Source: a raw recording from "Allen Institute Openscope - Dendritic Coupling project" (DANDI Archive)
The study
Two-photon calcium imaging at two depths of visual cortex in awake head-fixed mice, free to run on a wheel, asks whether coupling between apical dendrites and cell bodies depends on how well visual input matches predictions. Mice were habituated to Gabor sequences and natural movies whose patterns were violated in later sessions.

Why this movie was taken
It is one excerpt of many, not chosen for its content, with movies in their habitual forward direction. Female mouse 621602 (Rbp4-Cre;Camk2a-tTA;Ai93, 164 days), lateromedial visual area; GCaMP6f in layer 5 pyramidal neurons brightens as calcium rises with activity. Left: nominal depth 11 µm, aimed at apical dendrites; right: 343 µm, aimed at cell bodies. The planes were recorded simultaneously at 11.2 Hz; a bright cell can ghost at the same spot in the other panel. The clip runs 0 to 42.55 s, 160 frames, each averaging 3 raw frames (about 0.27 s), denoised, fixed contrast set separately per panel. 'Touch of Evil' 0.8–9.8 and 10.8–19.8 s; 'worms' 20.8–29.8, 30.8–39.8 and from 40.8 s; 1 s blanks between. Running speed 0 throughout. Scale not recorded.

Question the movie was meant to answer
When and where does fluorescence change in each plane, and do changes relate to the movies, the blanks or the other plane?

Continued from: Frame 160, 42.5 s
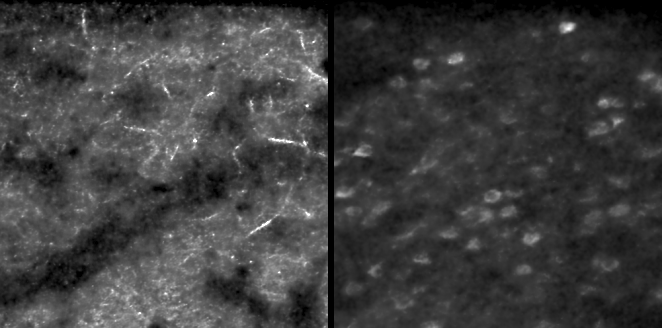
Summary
Layer 5 pyramidal neurons send apical dendrites from their deep somata to tufts near the surface; spikes, or calcium entry within dendrites, raise GCaMP6f fluorescence. In this still mouse, firing was sparse and passed among changing small groups. The central soma burst before the first movie (0.3–0.5 s). Three somata rose together at 4.5 s as lower-left tuft branches lit, but this group did not return at 14.5 s. The upper-left soma saturated near 7.8 s and brightened more weakly at the matching 17.7 s. During 'worms', a left-side soma burst at 23.0 and 32.9 s, about 2.1 s into each showing. Tuft events with largely different branches came at 5.9, 9.9, 26.8 and 38.5 s. The strongest ran from 41.2 s to the last frame, passing through successive branches. Tuft branches usually faded within about a second, while some somata stayed bright longer, probably through more spikes and slower calcium clearance. Slow changes in overall brightness were shared by both planes and by vessels, so they are probably stray screen light.

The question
Partly. When and where is clear: brief branch events above, and bursts in individual somata below. Movie relation is weak: the left-side soma repeated well and the upper-left one partly, but across about 30 deep structures, almost all somata, the two showings of a movie resembled each other no more than showings of different movies (correlation −0.16 and 0.18, against −0.08 to 0.30). The oblique dendrite rose at 21.4 and 31.6 s but also at 28.6 s, and not near 41.4 s. Blanks did not silence cells: 5 of 49 somatic onsets fell in the 11% of the clip that was blank. Between planes, most tuft events coincided with somatic bursts (4.5, 9.9, 11.5, 26.8, 31.8, 38.5, 41.7 s), but those at 5.9 and 30.5 s did not, and many somatic bursts had no visible tuft event. In primary visual cortex almost all tuft events appear in the soma, while about 40% of somatic events fade before the tuft (PMC6974354), which fits this asymmetry. No branch was traced to a soma and no violated movie was shown, so coupling and its dependence on prediction remain unresolved.

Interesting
First, the lower-left tuft branches lit only at 4.5, 11.5 and 31.8 s, each time with the largest bursts of one soma, just below the central cell (correlation 0.85; no more than 0.39 when one trace was shifted in time). Its smaller burst at 19.8 s left them dark, as expected if weaker spike trains fail to reach the tuft. I am moderately confident that this cell is the parent; shared input is the alternative. A dense image stack or single-cell labelling could trace the connection.

Second, the strongest tuft event came in steps. One branch led with a right-edge soma (41.5 s), many followed with two right-side somata (41.7 s), and a horizontal branch lit with a soma beside the upper-left cell (42.3 s). Several neurons recruited in turn is my preferred reading, at low to moderate confidence, because three coincidences could be chance. Longer recordings could test whether each pairing recurs.

Third, the upper filled soma stayed bright and nearly constant, without a dark nucleus, and what is probably the same cell is still the bright one in this mouse one and four days later. Nucleus-filled GCaMP is linked to heavy, prolonged expression and weaker responses (PMC9699699), so I am fairly confident that this is expression rather than bursting. Imaging at a calcium-insensitive excitation wavelength would settle it.

